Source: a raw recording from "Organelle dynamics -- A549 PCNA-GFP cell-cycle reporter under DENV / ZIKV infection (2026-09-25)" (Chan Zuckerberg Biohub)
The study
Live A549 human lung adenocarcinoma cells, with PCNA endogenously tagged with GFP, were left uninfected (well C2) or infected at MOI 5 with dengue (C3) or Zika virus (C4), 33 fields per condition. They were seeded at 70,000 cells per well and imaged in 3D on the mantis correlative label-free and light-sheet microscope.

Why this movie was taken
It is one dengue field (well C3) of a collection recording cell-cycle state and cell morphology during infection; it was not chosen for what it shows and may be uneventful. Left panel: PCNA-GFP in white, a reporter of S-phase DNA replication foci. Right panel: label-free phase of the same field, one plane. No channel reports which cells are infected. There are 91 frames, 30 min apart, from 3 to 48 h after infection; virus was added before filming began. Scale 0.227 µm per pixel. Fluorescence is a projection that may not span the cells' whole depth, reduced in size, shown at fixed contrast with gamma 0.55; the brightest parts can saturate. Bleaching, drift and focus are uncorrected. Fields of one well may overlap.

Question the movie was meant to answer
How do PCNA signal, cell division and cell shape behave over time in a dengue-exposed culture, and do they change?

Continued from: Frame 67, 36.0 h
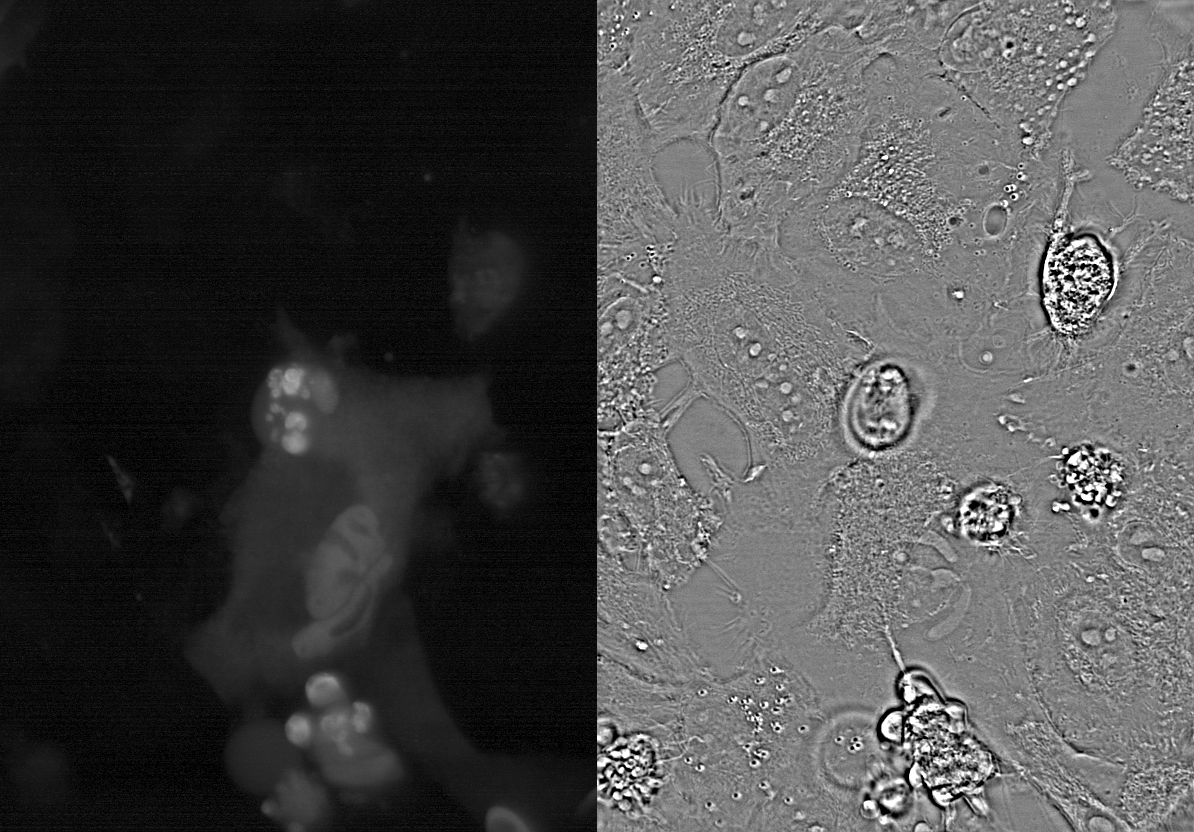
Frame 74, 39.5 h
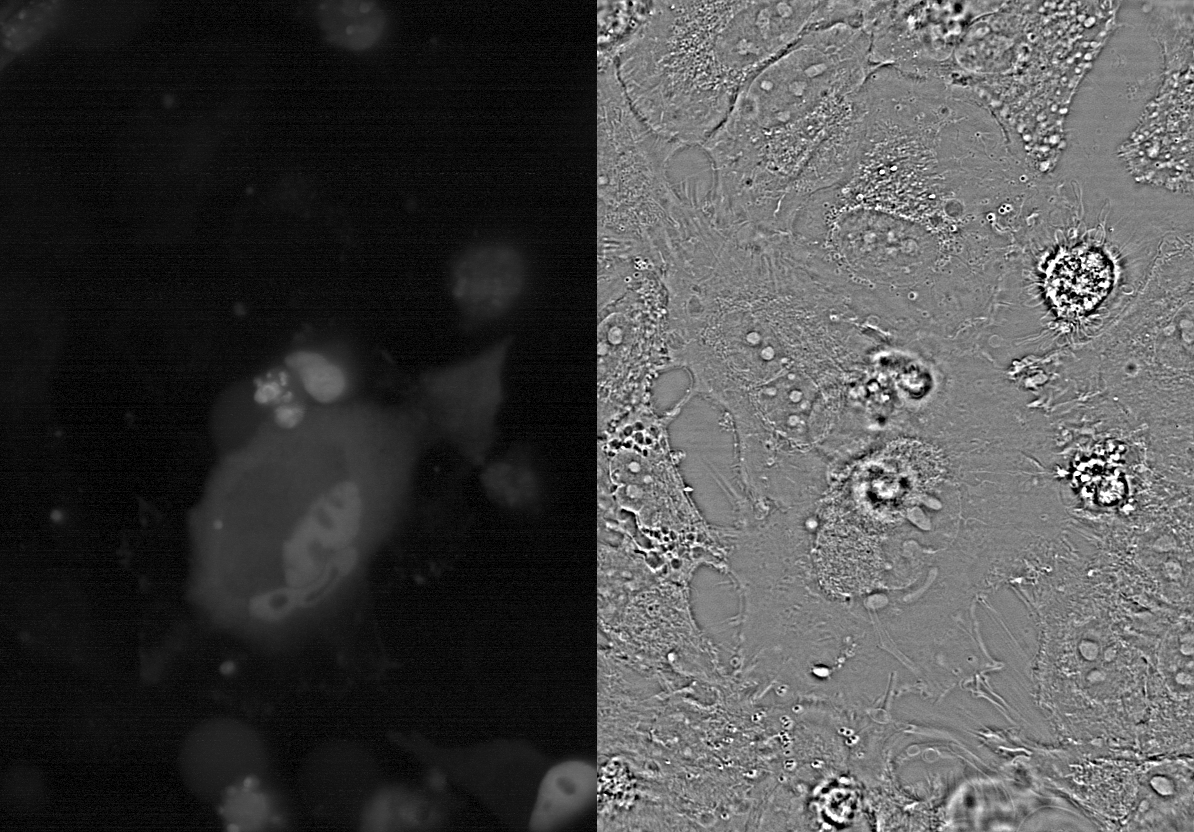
The surviving tracked daughter is losing its spread shape, but is not yet clearly dying. Its margin rounds from about 38 h, and by 39.5 h the cell is a compact oval joined only by a thin neck to a PCNA-containing piece left at its former upper corner. Adhesion loss plus actomyosin contraction would do this, perhaps as early apoptosis, though it has no blebs. Its nucleus becomes more deeply lobed, one lobe enclosing a PCNA-free hole, without fragmenting. PCNA still shows no foci about 19 h after division, suggesting prolonged G1 or arrest. A second PCNA-containing cell, whose long process lay against it, draws that process back between 39 and 39.5 h.

One dead sister's remnant from the right-hand pair moves onto this daughter by about 37 h and stays over its organelle-rich region; surface transport or early engulfment could explain this. The lower corpse turns pale and ghost-like by 39 h, supporting secondary necrosis, then leaves its site. A contracted cell appears at the top edge by 37 h and has clumped PCNA by 39.5 h.

Neighbouring survivors develop vacuoles; one clears them by 39.5 h. Such reversible stress is compatible with infection but not specific to it.

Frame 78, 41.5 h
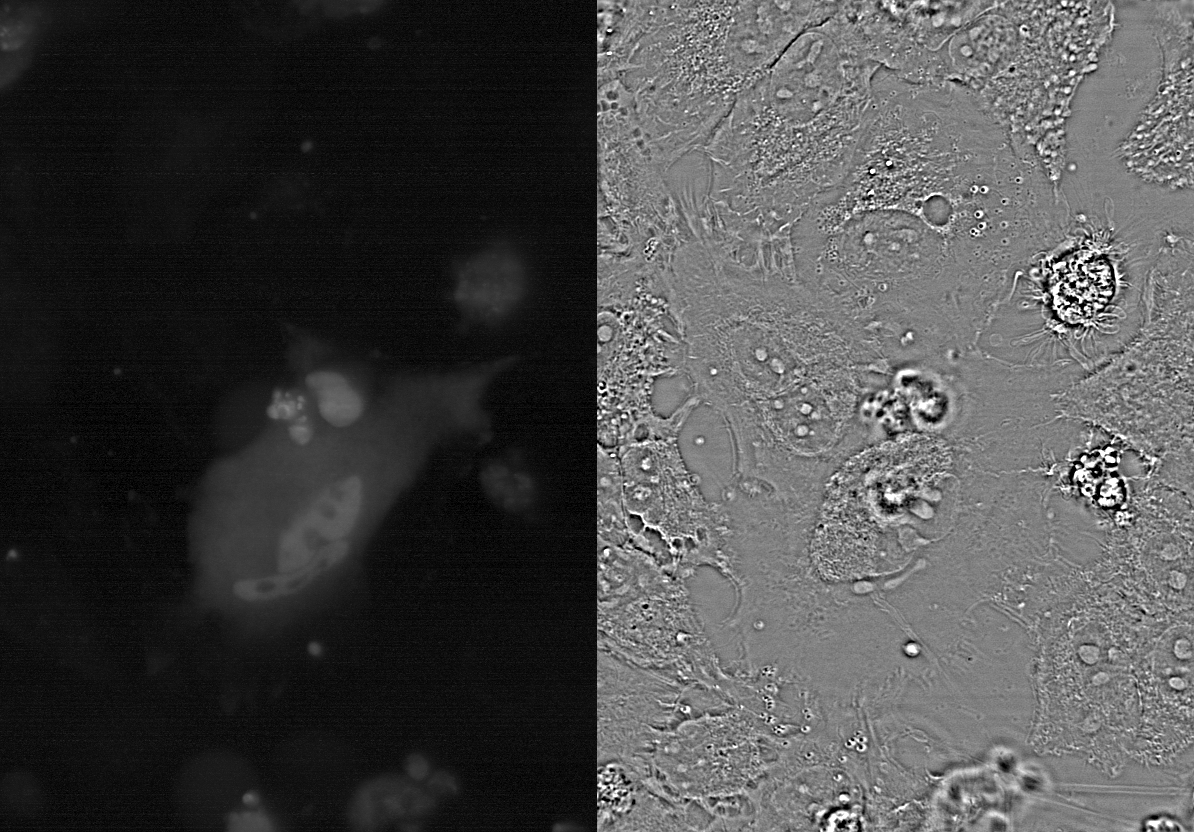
The surviving tracked daughter is not dying yet: it is reshaping. The thin neck to its outlying corner thickens from 40 h until by 41 h it is one tapered process, so the compaction was either partial detachment or migratory remodelling, with no apoptotic sign so far. The nucleus stays lobed, its lower lobe lengthening slightly, with no fragmentation. PCNA still forms no foci about 21 h after division, consistent with prolonged G1 or arrest.

Death continues elsewhere. The bright PCNA cell at the lower right corner, flat at 40 h, contracts by 40.5 h, and its retracting body mostly leaves the field by 41 h; probable apoptosis, but fragmentation is unseen.

Living cells keep remodelling. In the granular cell above, a large clear vacuole moves from the margin at 40 h to the nucleus by 41.5 h, probably a macropinosome carried inward. A right-hand neighbour advances a ruffled edge into the gap between corpses. The left-hand cell's vacuoles partly clear. None of this identifies infection.

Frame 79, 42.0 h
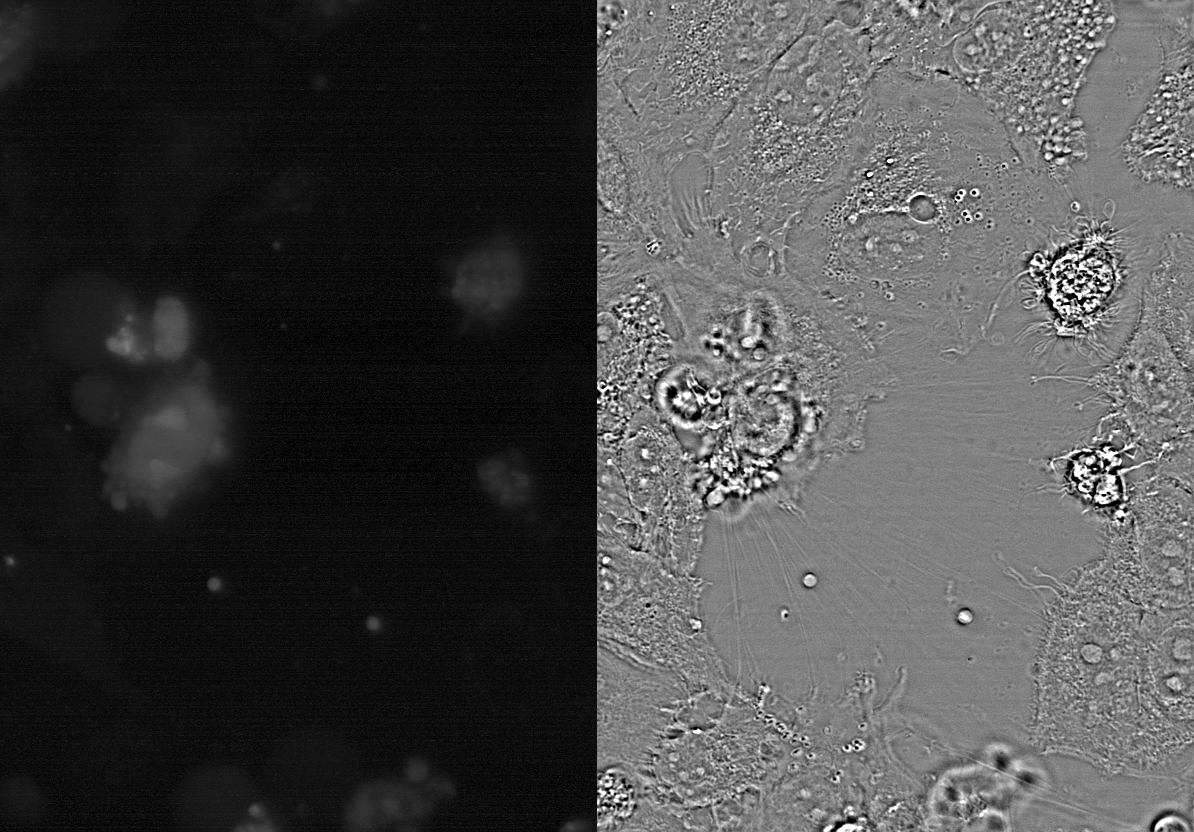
The surviving tracked daughter now collapses, probably by apoptosis, about 21.5 h after its birth. Within half an hour its broad body and tapered process pull in toward the left-hand neighbours, leaving a bare patch crossed by long, fanned retraction fibres. The compact cell is covered in blebs, as expected when actomyosin contracts strongly and membrane detaches from the cortex. Mitotic rounding could also strip adhesions, but the irregular blebbing and the absence of any preceding S phase argue against it.

Its lobed nucleus no longer has a clear outline: PCNA is spread through the cell with only two faint brighter patches. A leaking nuclear envelope would do this, though thickened cytoplasm could mask the nucleus. The spindly cell's remains travel with it, so they were probably attached. The compaction by 39.5 h may have been an early failure of adhesion.

The granular cell above stays spread, its vacuole still beside the nucleus. Dengue remains a possible cause, unproven here.

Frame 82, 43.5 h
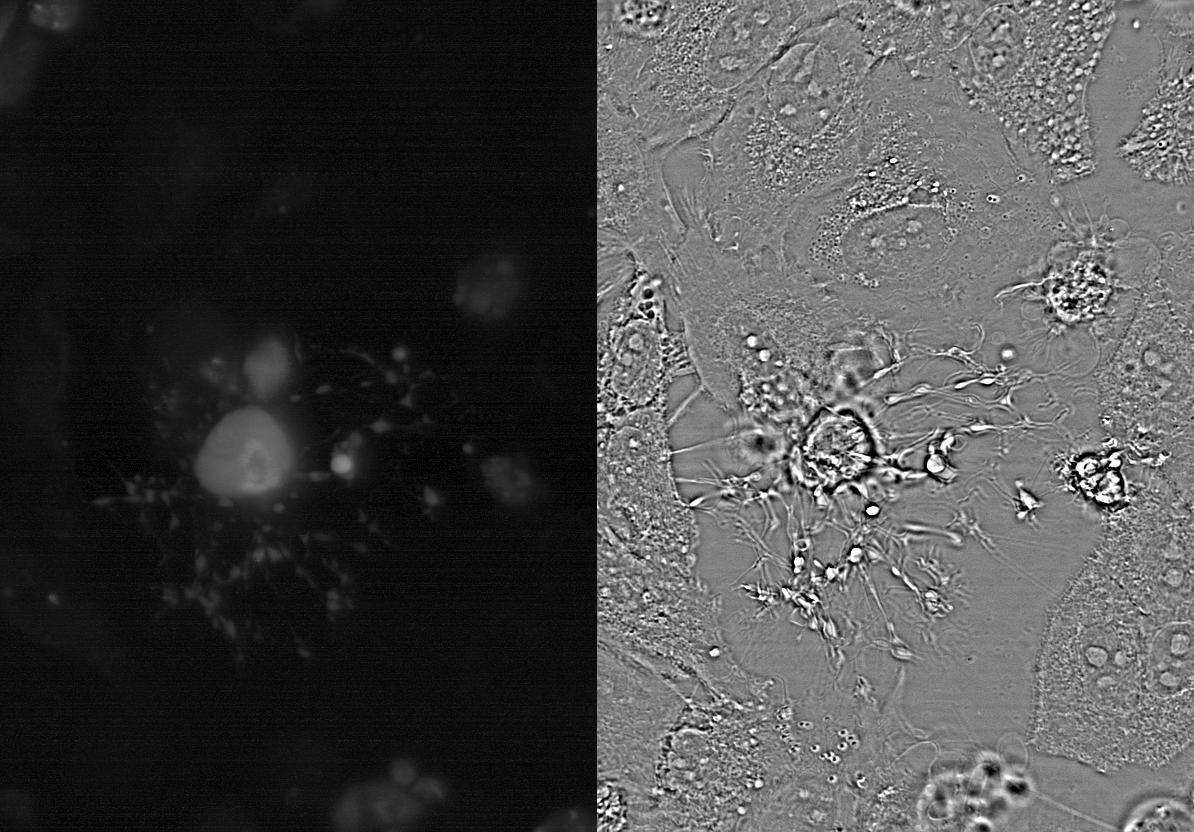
The tracked daughter is coming apart at its edges, strengthening the case for apoptosis. By 42.5 h its blebs have largely smoothed out. By 43 h it is a rounded body shifted into the bare patch, ringed by branched, PCNA-containing processes, which by 43.5 h have become strings of beads, some apparently separate. Either it respread between frames and contracted again, stretching its anchored cytoplasm into tubes, or it pushed out beaded apoptopodia, which other dying cells use to release apoptotic bodies. Loss of cytoskeletal support would let membrane tension pinch thin tubes into beads. The main body keeps bright PCNA, so its membrane is probably still largely sealed. A brighter fold around a PCNA-poor hole may be the collapsed lobed nucleus, but no fragmentation is clear.

The granular cell's large vacuole shrinks and disappears by 43.5 h, as a macropinosome would when losing fluid. Clear balloons beside the upper-right corpse suggest secondary necrosis. Dengue's role remains unresolved.

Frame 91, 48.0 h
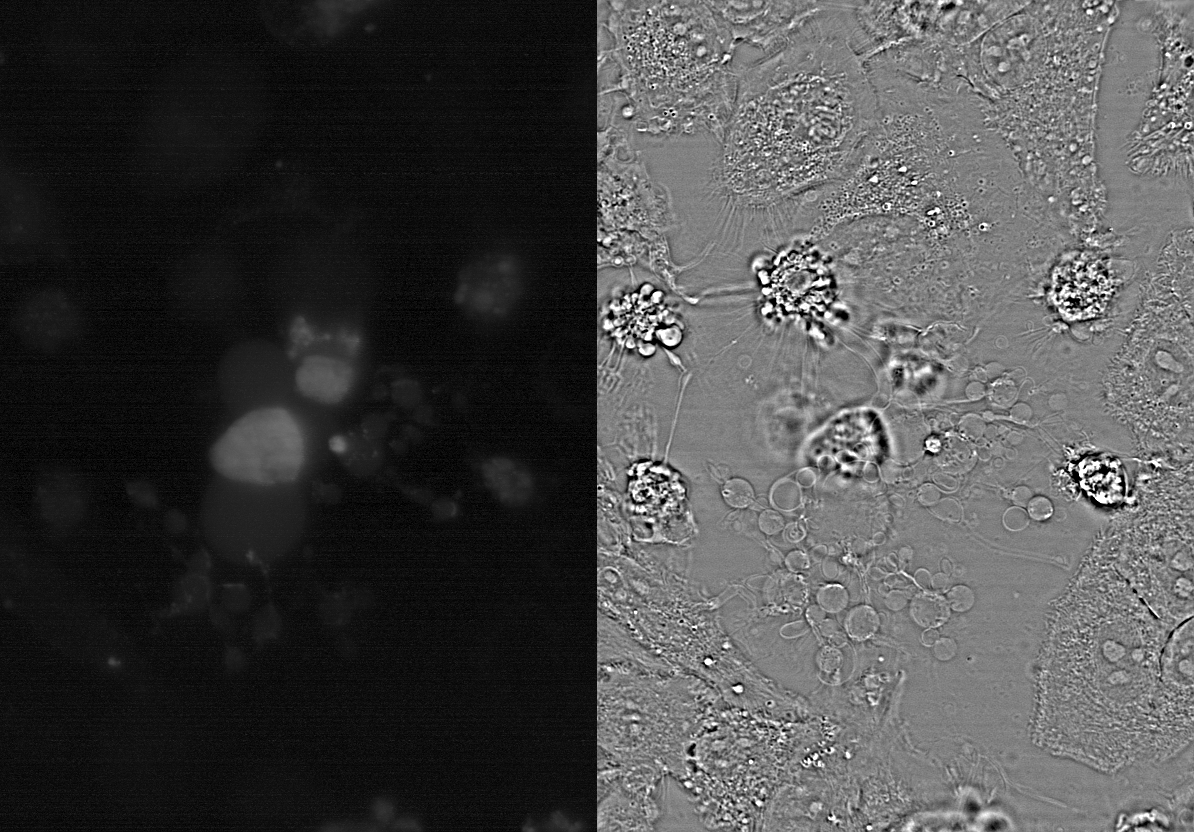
The tracked daughter passes from apoptotic shrinkage into swelling, most likely secondary necrosis. Smooth, PCNA-filled balloons bulge from its body by 45.5–46 h; by 48 h two remain, larger and dimmer. Failing ion pumps would let water enter and lift membrane off the cortex, diluting soluble PCNA, though slow leakage could add to the dimming. The balloons still hold PCNA, so they have not fully ruptured, and the compact core stays bright. The beaded processes swell in parallel, from spindles at 45 h to pale spheres by 48 h, so these pieces probably fail osmotically too. The nuclear fold fades without clear fragmentation.

Three neighbouring PCNA-dim cells on the left contract and bleb by 45.5, 47 and 48 h, opening the sheet further, while a cell at the top contracts at 45.5 h and no such rounded body is there at 46 h, and cells at the lower right stay flat with clear nucleoli. This culture thus shifted from completing S phase and mitosis to widespread death. Dengue fits that timing, but only uninfected fields could separate it from light stress.

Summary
PCNA reports replication here because clamps gather at active forks and disperse when synthesis ends. Dengue copies its RNA in the cytoplasm, so any effect on this cycle would be indirect. Early on, the cycle ran normally. The large flat cell moved from early or mid S phase (3 h) through late S (13.5 h) into G2 (15–16 h), lost its nuclear envelope by 19.5 h, and had divided by 20.5 h. The upper and spindly cells entered S phase at about 12–13.5 h, and PCNA-dim cells divided at about 16, 24, 24.5 and 27 h. Both tracked daughters rebuilt nuclear PCNA by 23 h but never showed replication foci.

From about 25.5 h, cells began contracting and blebbing, probably in apoptosis, yet one more division was completed at about 32 h. The spindly cell lost its foci by 29 h and was blebbing by 30 h. The lower daughter collapsed by 33.5 h and the upper by 42 h, both after vacuolation and nuclear lobulation. Remains then swelled into PCNA-filled balloons, suggesting secondary necrosis. By 48 h the sheet had large gaps, though some flat cells survived.

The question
PCNA pattern, division and shape all change. No tracked nucleus showed foci after 28.5 h, and no clear division was seen after about 32 h, but few cells carry bright PCNA, so a culture-wide arrest is not shown. Infection is unmarked. Two uninfected fields filmed in the same way kept entering S phase and dividing late in the movie, stayed nearly confluent and held at most one clear corpse at 48 h, whereas another field of the dengue well also filled with blebbing cells. Imaging alone is therefore an unlikely cause. Dengue is the likelier one, but this compares one well with another. In other work, death of dengue-infected A549 cells at this dose became prominent by 48 h (PMC3817122) and was little evident at 28 h in a second study (PMC3966871), so the first deaths here are early.

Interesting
1. The spindly cell's PCNA went from mid-S-like foci to smooth within half an hour, about 1 h before blebbing. Normal S phase also ends that fast, but after separate late foci, which were not seen. Replication may shut down before apoptosis becomes visible. Confidence is moderate, from one cell; imaging every few minutes with a caspase reporter, with and without a caspase inhibitor, would test the order.

2. Both daughters developed PCNA-free vacuoles and then a nuclear lobe (28.5–31 h and 34.5–35 h) before dying, and neither replicated in 13 and 21.5 h. In an uninfected field, daughters showed foci within about 8–10 h of division. The order is fairly secure, its cause unknown; lobed nuclei also occurred at 3 h in the other dengue field, so they are not specific to late infection. Lamin, p21, dsRNA and dengue NS3 staining, compared with uninfected cells, would help.

3. The upper daughter's beaded processes and main body swelled while retaining PCNA (45–48 h). Detached fragments may stay sealed for hours, possibly carrying viral material. Sealing is probable, the viral cargo speculative; a membrane-impermeant dye plus envelope-protein and dsRNA staining would test both.

